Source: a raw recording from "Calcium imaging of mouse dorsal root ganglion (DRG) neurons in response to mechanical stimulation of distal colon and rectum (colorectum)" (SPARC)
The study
The authors image sensory neurons in mouse dorsal root ganglia (DRG) still connected to the colorectum ex vivo, to characterise how colorectal afferents respond to mechanical and chemical stimuli and in which ganglia they lie.

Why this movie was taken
It is one of many routine recordings across ganglia, animals and stimuli, not selected for its content. It shows the T13 DRG of mouse 20200129 (female, 15.5 weeks, saline group). The stimulus, read from the file name, is mucosal shear (fluid flow along the colorectal lining); its onset is not recorded. VGLUT2 neurons express GCaMP6f (brighter when calcium rises); widefield. Only a small share of a ganglion's neurons serve the colon. Top: fluorescence, reduced in size. Bottom: same field, aligned, each spot's rise over baseline relative to its surroundings (black none, white 4%), lightly smoothed in space and time; field-wide changes are hidden, and focus shifts, movement or debris can light it up. Rings or crescents there when tissue shifts are probably dust. 175 frames, 0 to 34.8 s, one kept in 12, so brief events can be missed. Scale not recorded.

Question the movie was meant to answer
Do any neurons in this ganglion change their calcium signal during the recording with mucosal shear, and if so, which and when?

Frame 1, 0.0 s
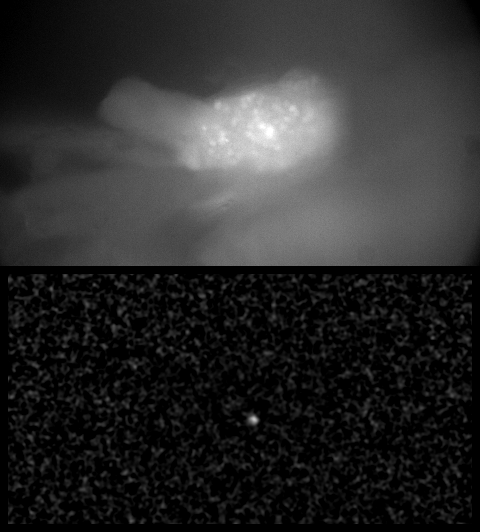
This is the T13 dorsal root ganglion, a cluster of sensory cell bodies that each send one axon branch to the periphery and another to the spinal cord. The blunt trunk leaving one end is probably a root or nerve. T13 is one of the thoracolumbar ganglia that supply the mouse distal colorectum, but colorectal neurons are a small minority even in L6, where they concentrate (PMC6513768). When deformation opens mechanically gated channels in the gut wall, spikes travel along the axon. Those that invade the soma open voltage-gated calcium channels, and GCaMP6f brightens within a fraction of a second, then fades more slowly as calcium is pumped out and stored. Mucosal shear tests whether flow over the lining drives any of these VGLUT2 neurons, the glutamatergic class that includes the vast majority of colorectal afferents (PMC6513768).

The ganglion is mostly quiet now. Dozens of somata glow, but this resting brightness reflects indicator level, depth and basal calcium rather than firing. One soma-sized spot near the ganglion's lower margin, away from the brightest cluster, is already above its baseline, so one neuron probably holds raised calcium as the recording opens. It could be firing spontaneously, recovering from earlier activity or already answering shear; with no recorded onset and a single frame, these cannot be separated, nor can a small focus shift be excluded.

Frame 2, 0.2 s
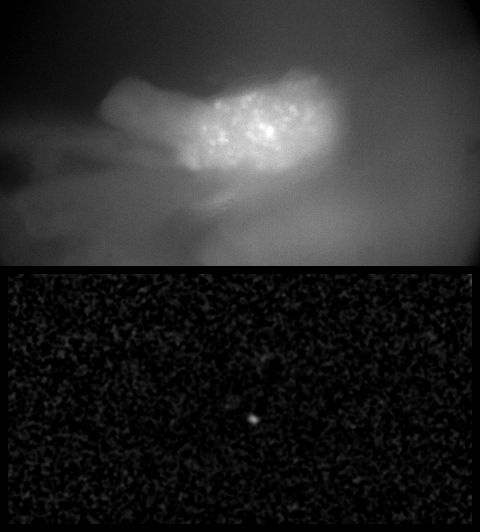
The same single neuron near the ganglion's lower margin still holds calcium above its baseline, and no other soma has clearly joined it. Its signal stays compact and in place but is already about a fifth weaker than at the start, so clearance has probably begun. That it persists in place makes random noise less likely, although temporal smoothing partly links frames this close together.

A fifth of a second is short compared with the time a DRG soma usually takes to clear a calcium load, so a partial loss fits the tail of earlier firing better than spikes that are still loading the cell, though two frames cannot settle it. The neighbouring cells' quiet argues against a broad tissue shift, but not against a local focus change or debris. If shear has begun, it has not visibly recruited a group of neurons. Whether this cell decays smoothly or rises again will be more informative.

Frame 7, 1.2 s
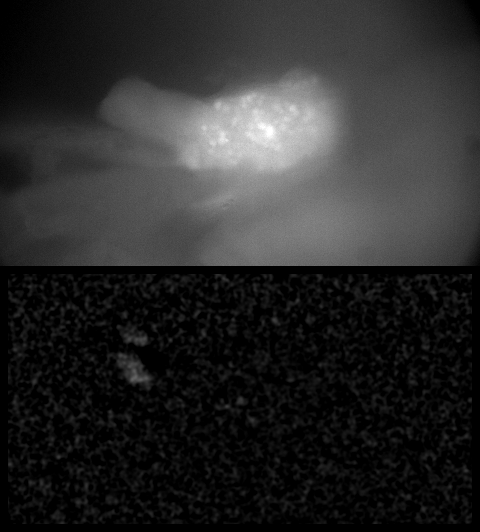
The neuron near the ganglion's lower margin has let its calcium fall back: its signal shrinks steadily from 0.2 s and is almost lost in the noise by 0.8 s, with no renewed rise by 1.2 s. A smooth decline over about half a second suits the end of a short burst, with pumps and mitochondria clearing a small load while GCaMP6f releases its calcium. Sustained firing now looks less likely. Debris or a focus change remains possible.

The new signal lies at the blunt end of the nerve or root trunk, where axons run and clustered somata are not expected. It forms two broad patches, one along the trunk's edge, separated by a darker gap, and builds gradually. This pattern probably reflects the trunk shifting or tilting, perhaps as flow or handling tugs the tissue, rather than axonal calcium. One faint spot within the ganglion is too weak to count as a response, so no recruitment by shear is evident.

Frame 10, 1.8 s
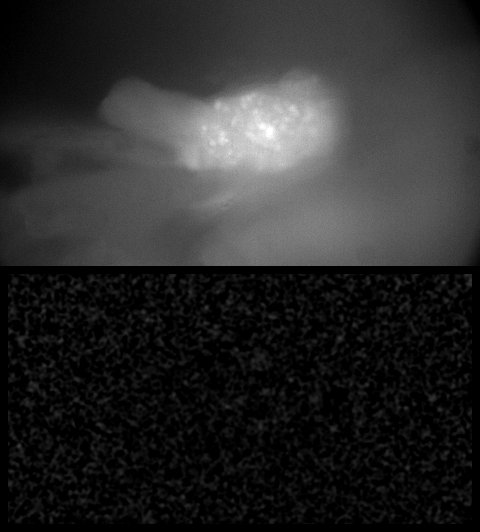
The ganglion is quiet again: no soma stands clear of the noise at 1.8 s, the neuron near the lower margin has not risen again, and the faint spot seen within the ganglion at 1.2 s has gone. That cell's earlier signal therefore stays a single, unrepeated event, with no sign so far of continuing discharge or of a group of neurons recruited by shear.

The signal at the blunt end of the trunk holds until 1.4 s, then collapses by 1.6 s and is gone by 1.8 s. Both patches fade together with the dark area beside them, as expected if the trunk settled back or something drifted off it. Speed alone would not exclude axonal calcium, since GCaMP6f can decay this fast after a few spikes. However, a brief paired rise and dip over so broad an area, without any responding soma, probably reflects movement or debris.

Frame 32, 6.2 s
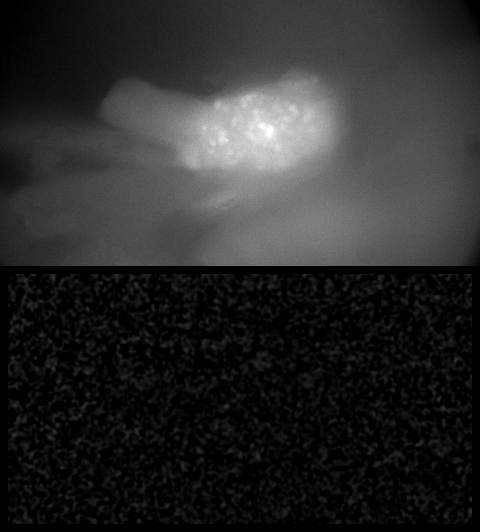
One neuron near the ganglion's lower margin appears to be firing in repeated short bursts. Its compact calcium signal starts up again just after 2.0 s and peaks at 2.6 s, dips to under half by 3.0 s, rises to a higher peak at 3.6 s, is nearly lost at 4.6 s, peaks once more at 5.2 s and is gone by 6.2 s. It lies at the place active at the start, so this is one cell discharging repeatedly. The second volley arrives before the first load has cleared, so calcium stacks to a higher level; before the third, pumps and mitochondria have almost caught up. The peaks are 1.0 and 1.6 s apart, and spike counts cannot be read from them.

A fainter spot between this soma and the brightest cluster returns briefly around 4.6 s, when the neuron is at its trough, and stays too weak to call a second active cell. The trunk's broad patches and dark area return weakly at 3.2 to 4.0 s, again suggesting tissue movement. They are absent or barely visible at 2.6 and 5.2 s, when the soma is bright, so trunk movement alone explains its signal poorly; local motion or debris remains possible. With no clear recruitment of other somata, this could be one shear-sensitive afferent or a spontaneously active cell.

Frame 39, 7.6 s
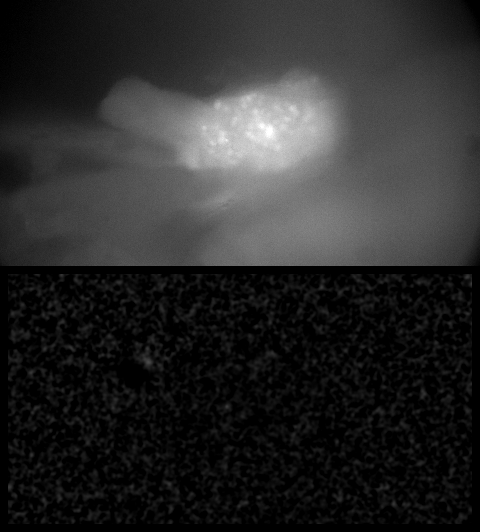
The ganglion stays nearly silent: no neuron shows a calcium rise as clear as the earlier bursts, and no group is recruited. The intermittently active neuron near the lower margin sits at its baseline throughout, so it has paused and its last load is fully cleared. A faint, compact spot closer to the trunk, visible at 6.6 to 6.8 s, sinking by 7.4 s and weakly back at 7.6 s, is a different site. It has flickered at about this strength since the recording began, so it could be a cell with slightly raised calcium, but it is too close to the noise to count as a burst.

The trunk's patch appears at 6.4 s, changes shape and place through 7.2 s, vanishes at 7.4 s and returns beside a dark area at 7.6 s. Axons firing in a fixed bundle should brighten the same place each time, so this wandering pair of gain and loss strengthens the case for trunk movement or drifting debris. If shear is under way, its effect on these somata is minimal.

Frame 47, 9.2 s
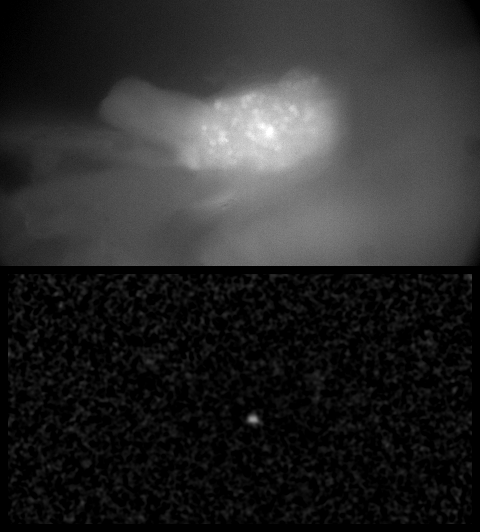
One neuron near the ganglion's lower margin fires again, in its strongest burst so far. Its calcium signal is barely detectable at 8.4 s, stands well clear of the noise by 8.6 s, peaks at 8.8 s and has lost about a quarter by 9.2 s while still high. A rise within half a second suits a volley of spikes opening somatic calcium channels, and the partial fall suits pumps beginning to clear it. The change is only a few percent, partly because widefield light from neighbouring and deeper tissue dilutes it.

By position this is the intermittently active cell described earlier, silent for the preceding two seconds.

The trunk's streak and dark area are strong from 7.8 to 8.2 s while the soma is dark, dip at 8.4 s, and are strong again at 8.8 s, together with the soma's peak. The overlap is a caution, but the same movement left the soma dark half a second earlier, so it explains the burst poorly. A faint spot toward the ganglion's far end from the trunk, clearest at 8.2 to 8.6 s, stays too weak to count as recruitment. Shear could be driving this one afferent, but so could spontaneous firing.

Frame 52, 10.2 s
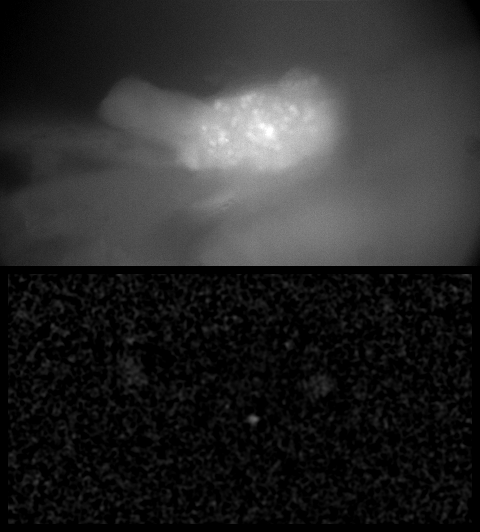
The active neuron near the ganglion's lower margin fires a second volley before the first has cleared, then lets calcium clearance take over. Its signal dips to 9.2 s, climbs to a second peak at 9.6 s, almost as high as the one at 8.8 s, stays high at 9.8 s, then falls through 10.0 s to less than half by 10.2 s. Because calcium rose again from a partly cleared level, renewed spiking and entry through somatic channels explain the prolonged signal better than slow clearance alone. The later fall probably means firing slowed or stopped, letting pumps and mitochondria catch up.

Toward the end of the ganglion away from the trunk, a faint diffuse patch grows from 9.6 to 10.2 s, so something near the faint far-end spot may be real. It is broader than the active soma: perhaps a deeper neuron blurred by widefield imaging, or a local focus shift. The trunk's streak is faint through the second peak and its broader patch returns only at 10.2 s, which supports calcium in the soma. Recruitment by shear is still unproven.

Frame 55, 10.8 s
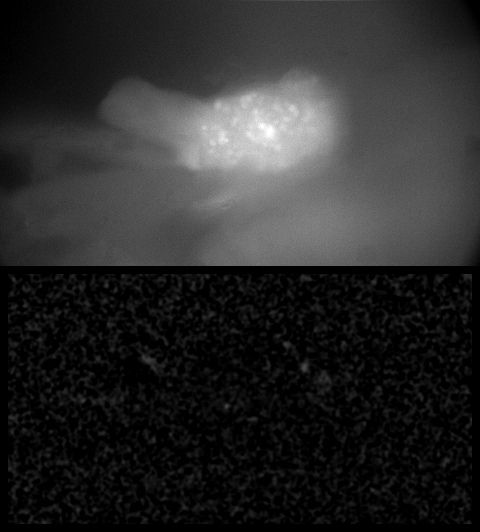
The neuron near the ganglion's lower margin has probably stopped firing, or nearly so, and is finishing its calcium clearance. Its signal weakens through 10.4 and 10.6 s and is almost lost in the noise by 10.8 s, so the fall from the 9.6 s peak has taken roughly a second. This suits pumps and mitochondria emptying a modest load, with no new volley to refill it.

Elsewhere, a compact, soma-sized spot emerges beside the diffuse far-end patch from 10.4 s and strengthens steadily to 10.8 s, as that patch weakens. The smaller spot nearer the trunk, which has flickered since the start, becomes a little clearer from 10.4 s, and a third faint one shows near the ganglion's upper far corner. They could be neurons firing a few spikes. The trunk's signal vanishes at 10.4 s and returns by 10.8 s as an oblique streak beside a dark area, suggesting renewed movement there, although the ganglion itself hardly shifts. The spots remain candidates, not established responses to shear.

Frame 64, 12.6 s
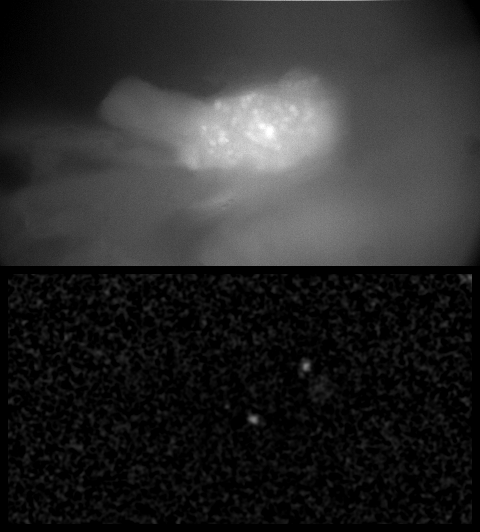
Two neurons now probably hold raised calcium, with different time courses. The intermittently active neuron near the lower margin fires again: its soma is indistinguishable from noise through 12.4 s, then stands out clearly at 12.6 s. That fast onset suits a fresh volley opening somatic calcium channels, about three seconds after its last peak.

The compact spot beside the far-end diffuse patch behaves differently, persisting in one place and strengthening gradually from 10.8 s to rival the lower neuron by 12.6 s. A second neuron firing steadily at a low rate could build calcium this way. The trunk's streak and dark area shrink by 12.0 s and vanish by 12.4 s while this spot stays bright, so trunk movement explains it poorly, though slow focus drift could still brighten it and the neighbouring patch. The candidate nearest the trunk only flickers weakly. The two time courses do not suggest one shared drive, and without an onset neither can be tied to shear.

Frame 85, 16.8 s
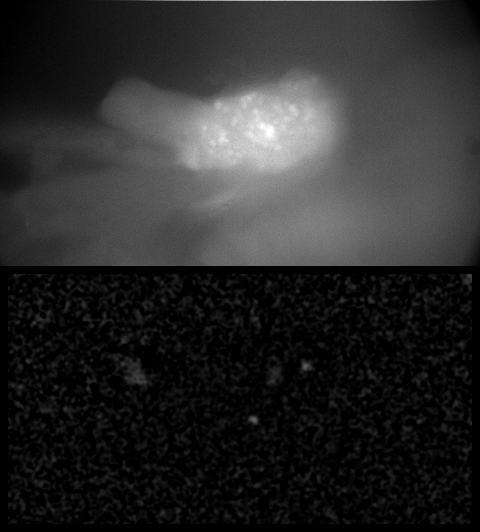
The active neuron near the ganglion's lower margin completes one burst and begins another. Its calcium climbs to its strongest peak so far at 13.0 s, drops to a weak remnant by 14.0 s, stays lost in noise from 14.6 to 16.2 s, then returns by 16.6 to 16.8 s. Each volley probably opens somatic calcium channels, and the load is cleared before the next. The last three onsets are roughly four seconds apart, hinting at recurrent drive, perhaps spontaneous discharge or pulsatile gut-wall stress, though three bursts are too few to establish a rhythm.

The far-end compact spot weakens from about 13.4 s to less than half by 14.4 s, then fluctuates at that reduced level, dimming again near 15.6 s and recovering by 16.4 s without ever returning to baseline. Low-rate firing at a varying rate would fit. The diffuse patch beside it vanishes, and another appears on its trunk-facing side at 14.8 s, dimming and returning much as the compact spot does. Shared input to a deeper neuron or a local focus change could explain this. Trunk movement returns clearly at 16.8 s, as this burst peaks, but was barely visible at the 13.0 s peak.

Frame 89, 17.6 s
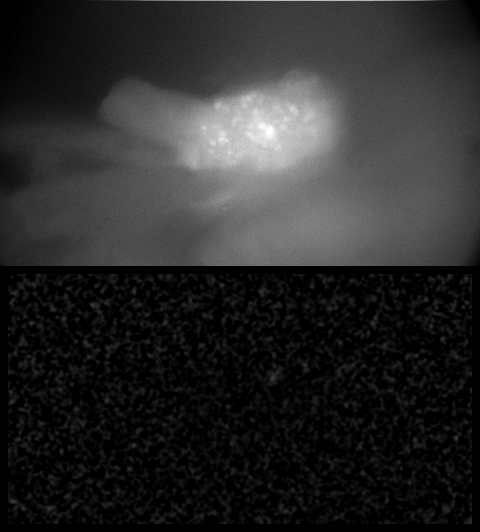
The ganglion falls almost silent as the lower-margin neuron's small burst ends early. Its calcium weakens at 17.0 s, is a remnant at 17.2 s and is lost in noise by 17.4 s. The burst reached only about a third of the 13.0 s peak, so a few spikes probably admitted a smaller load, which pumps and mitochondria soon cleared.

The far-end compact spot holds to about 17.2 s, fades at 17.4 s and is barely above the noise at 17.6 s, leaving the diffuse patch on its trunk-facing side, faintly. The two can therefore separate, which weakens my suggestion of shared input.

The trunk's signal also collapses between 17.0 and 17.4 s. With trunk, soma and far-end spot all fading within half a second, tissue settling or refocusing could contribute to this decline. Movement is an unlikely source of the 16.8 s rise itself: the trunk's larger disturbance at 1.2 to 1.4 s left the same soma falling, and the new signal is compact and in the same place as the earlier bursts. Neither cell is yet tied to shear.

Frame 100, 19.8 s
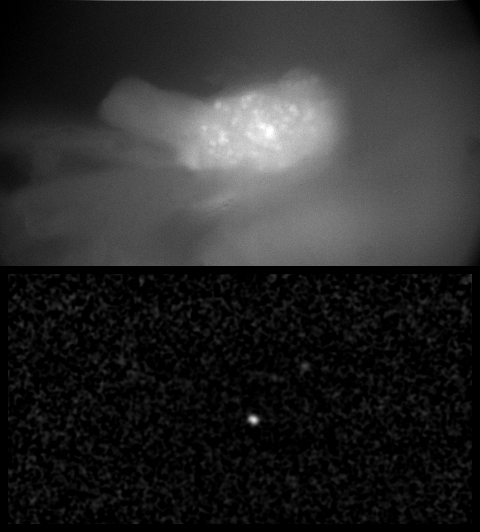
The neuron near the ganglion's lower margin fires again, strongly, and this event supports reading its signal as calcium. The soma is lost in noise through 19.0 s, emerges by 19.4 s and is strong and compact by 19.8 s, as expected if a volley of spikes is still loading it through somatic calcium channels faster than pumps clear it. The trunk shows only a faint patch at 19.0 to 19.4 s, which fades as the soma brightens, so tissue movement explains this rise poorly.

The burst begins about two and a half seconds after the weak 16.8 s event peaks, so the roughly four-second spacing I noted does not hold strictly. Irregular discharge, spontaneous or driven by uneven gut-wall stress, is now likelier than a fixed rhythm.

The far-end compact spot returns by 18.0 s, weakens by 18.8 s and strengthens again at 19.4 s, but it begins to fade by 19.8 s, as the lower neuron climbs. It remains a candidate, and no wider recruitment by shear is evident.

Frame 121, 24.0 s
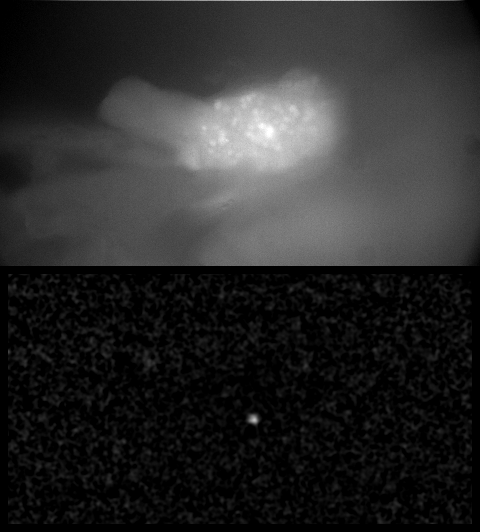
The lower-margin neuron fires a double burst, falls silent, then fires again. Its calcium dips to about 60% of its peak by 20.4 s but rises to a second peak at 20.8 s, so a new volley arrives before the first load is cleared. It then falls to about half by 21.4 s, is a remnant at 21.8 s and is lost in noise from 22.0 to 22.6 s. It returns by 23.0 s, builds more gradually than before to a peak at 23.8 s and has just begun to fall at 24.0 s, suggesting that spikes admitted calcium over most of a second before pumps overtook them. The trunk's clear movement comes at 21.2 s, after the second peak, and only traces of it accompany the new rise.

This onset comes roughly three and a half seconds after the last, so the bursts look loosely recurrent, with variable gaps. Intrinsic discharge or pulsatile stress on gut endings could pace them.

The far-end compact spot fades from 20.4 s and is back only as a weak flicker at 23.8 to 24.0 s. Its long bright period did not follow the lower neuron's bursts, which argues against tight shared drive. No other neuron is clearly recruited, and shear remains unproven as the cause.

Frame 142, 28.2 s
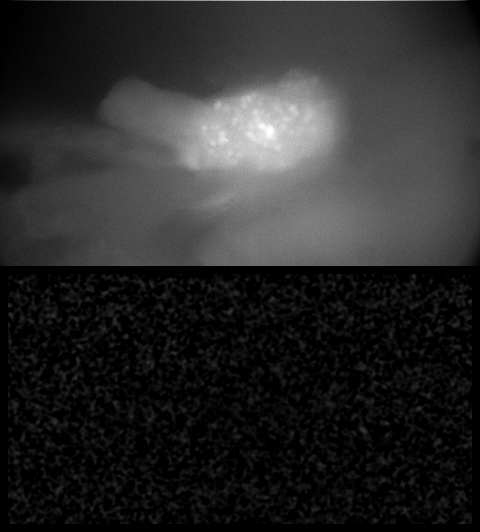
The neuron near the ganglion's lower margin stops firing and stays quiet. Its calcium is strong at 24.0 s, a weak remnant at 24.8 s and lost in noise by 25.2 s, a fall to half in under a second that resembles its earlier declines. This suits a volley that ended cleanly, leaving a load for pumps and mitochondria to clear. No rise follows through 28.2 s, the longest silence so far and about five seconds since the last onset, so the roughly four-second recurrence looks less dependable again. Intrinsic excitability may be waning, or the drive from the gut wall may have weakened; neither can be tested without the stimulus timing.

The whole ganglion dims together by well under one percent around 26.6 s and then recovers, more like a passing shadow or focus shift than a fall in calcium, and no soma stands out from it. The trunk's patch returns faintly at 26.8 and 27.6 s while the lower soma stays dark. Together with earlier bursts when the trunk was still, this further separates the neuron's signal from trunk movement. The far-end candidate flickers weakly until about 24.6 s and is then silent, and no other neuron is recruited.

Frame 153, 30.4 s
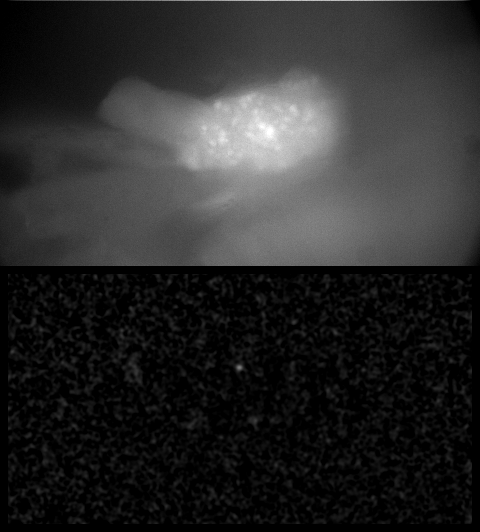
A different neuron probably becomes active near the ganglion's upper margin, the side opposite the intermittently bursting cell. Its site is lost in noise through 29.6 s, then a compact, soma-sized signal stands out at 30.0 s, peaks at 30.2 s and is slightly weaker but still bright and in place at 30.4 s. That fast onset suits a short volley of spikes opening somatic calcium channels, with clearance just beginning.

The trunk's streak and dark area grow from 29.0 to 29.6 s, just before this onset, so a slight shift of a bright soma or drifting debris remains possible. But similar streaks at about 8 and 12 s left this site dark, and the same site brightens briefly in other recordings of this ganglion, as a real cell should.

A faint spot near the lower margin at 30.4 s lies exactly on the earlier bursting neuron and is the first lift from its baseline in about five seconds, so that cell may be starting to fire again. A dim patch at the lower corner nearest the trunk is broader and may be movement. Even so, one clear late cell is not broad recruitment by shear.

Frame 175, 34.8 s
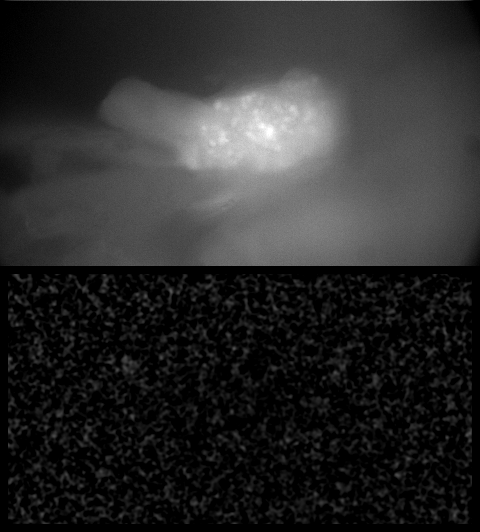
Two neurons are active close together before the ganglion ends the recording nearly silent. The bursting neuron near the lower margin fires once more: its calcium peaks at 30.6 s, at roughly two fifths of its strongest burst, falls to half by about 31.2 s and is lost by 31.4 s. It peaks about 0.4 s after the upper-margin neuron, whose signal fades over the same interval to a trace by 31.2 s. Both suit short volleys whose small loads are quickly cleared. The near-coincidence could reflect a shared drive, but one pairing could easily be chance, since none of the lower neuron's earlier bursts had an upper partner.

The trunk's patch also strengthens at 30.6 and 31.2 s and is gone by 31.8 s, so movement may add a little. The lower soma was unmoved by a larger trunk disturbance near 1.4 s, so it is unlikely to be the source. Faint traces within the ganglion near 34 s and on the trunk at 34.8 s are weak, and the noise is itself stronger in the last frame.

Overall, one neuron burst repeatedly until about 24 s, paused for over six seconds and fired weakly once near 30.6 s; another probably fired once near 30.2 s. The pause could reflect adaptation, the end of flow or spontaneous change; without stimulus timing, neither neuron can be called shear-sensitive.

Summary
Sensory neurons in this T13 ganglion carry signals from peripheral endings. In colorectal afferents, deformation can open mechanically gated channels and trigger spikes. When spikes invade the soma, calcium enters through voltage-gated channels, GCaMP6f brightens, and pumps and stores then clear the load.

Most somata stayed near baseline. One neuron near the lower margin probably fired repeated bursts. Its calcium was raised at 0 s and peaked at 2.6, 3.6, 5.2, 8.8, 9.6, 13.0, 16.8 (weak), 19.8, 20.8, 23.8 and 30.6 s (weak). Falls to half within about 0.4 to 0.8 s suggest modest loads; some volleys arrived before the last load had cleared. It was silent from about 25 to 30.2 s and again from 31.4 s. A weaker far-end spot was raised from 10.4 to about 20.4 s, never quite in step with the lower neuron, and flickered near 24 s. An upper-margin spot appeared once, from 29.8 to about 31 s. The trunk's shifting signals probably reflect movement or debris.

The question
The movie answers this partly. At least one neuron changes its calcium: the lower-margin cell, which is compact, stays in place and recurs from 0 to 31 s. The 19.8 s frame is the best evidence, because the trunk was quiet; 6.2 and 34.8 s show the same cell dark. The upper-margin event (30.0 to 30.4 s) is probably a second cell, because the same site also brightens in other recordings of this ganglion. The far-end spot (10.8 to 19.8 s) is a good candidate for a third, since it too recurs at that site elsewhere, though focus drift could contribute. No broad recruitment appears. Whether shear caused any of this is unanswered: onset is unknown, the first cell was already active at 0 s, and nothing identifies it as a colorectal afferent. Its site also brightens, more weakly, in a recording made probably during distension. That would fit a muscular-mucosal afferent, a class that responds to both shear and distension (PMC6513768), but equally a spontaneously active cell.

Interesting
1. The lower-margin neuron discharges in separate bursts. Bursts begin roughly 2.5 to 4 s apart until 24 s, and several hold two volleys about 1 s apart. Intrinsic excitability, gut contractions or pulsatile flow could pace it. I am confident of the bursts but not of any rhythm. Analysing all frames alongside flow and pressure records, then blocking gut muscle contraction or the nerve, would separate these causes; nerve lidocaine silences spontaneous firing arising in the periphery in inflamed mice (PMC11017743).

2. This neuron pauses for over six seconds after 24 s, then fires weakly at 30.6 s, about 0.4 s after the upper-margin cell peaks. Mechanical adaptation, the end of flow or chance could explain the pause, and a shared input or chance the pairing. Both events are clear, their cause unknown. Timed, repeated shear with no-flow controls would test it, and colonic retrograde tracing would show whether the cells serve the gut.

3. The far-end spot brightens over about two seconds and stays raised for about ten, without fixed timing relative to the lower neuron and sometimes with a diffuse neighbouring patch. It could be a second afferent firing at low rate, with a deeper cell nearby, or focus drift. My confidence that it is calcium is moderate. Confocal or two-photon imaging with a calcium-insensitive reference label would distinguish these.

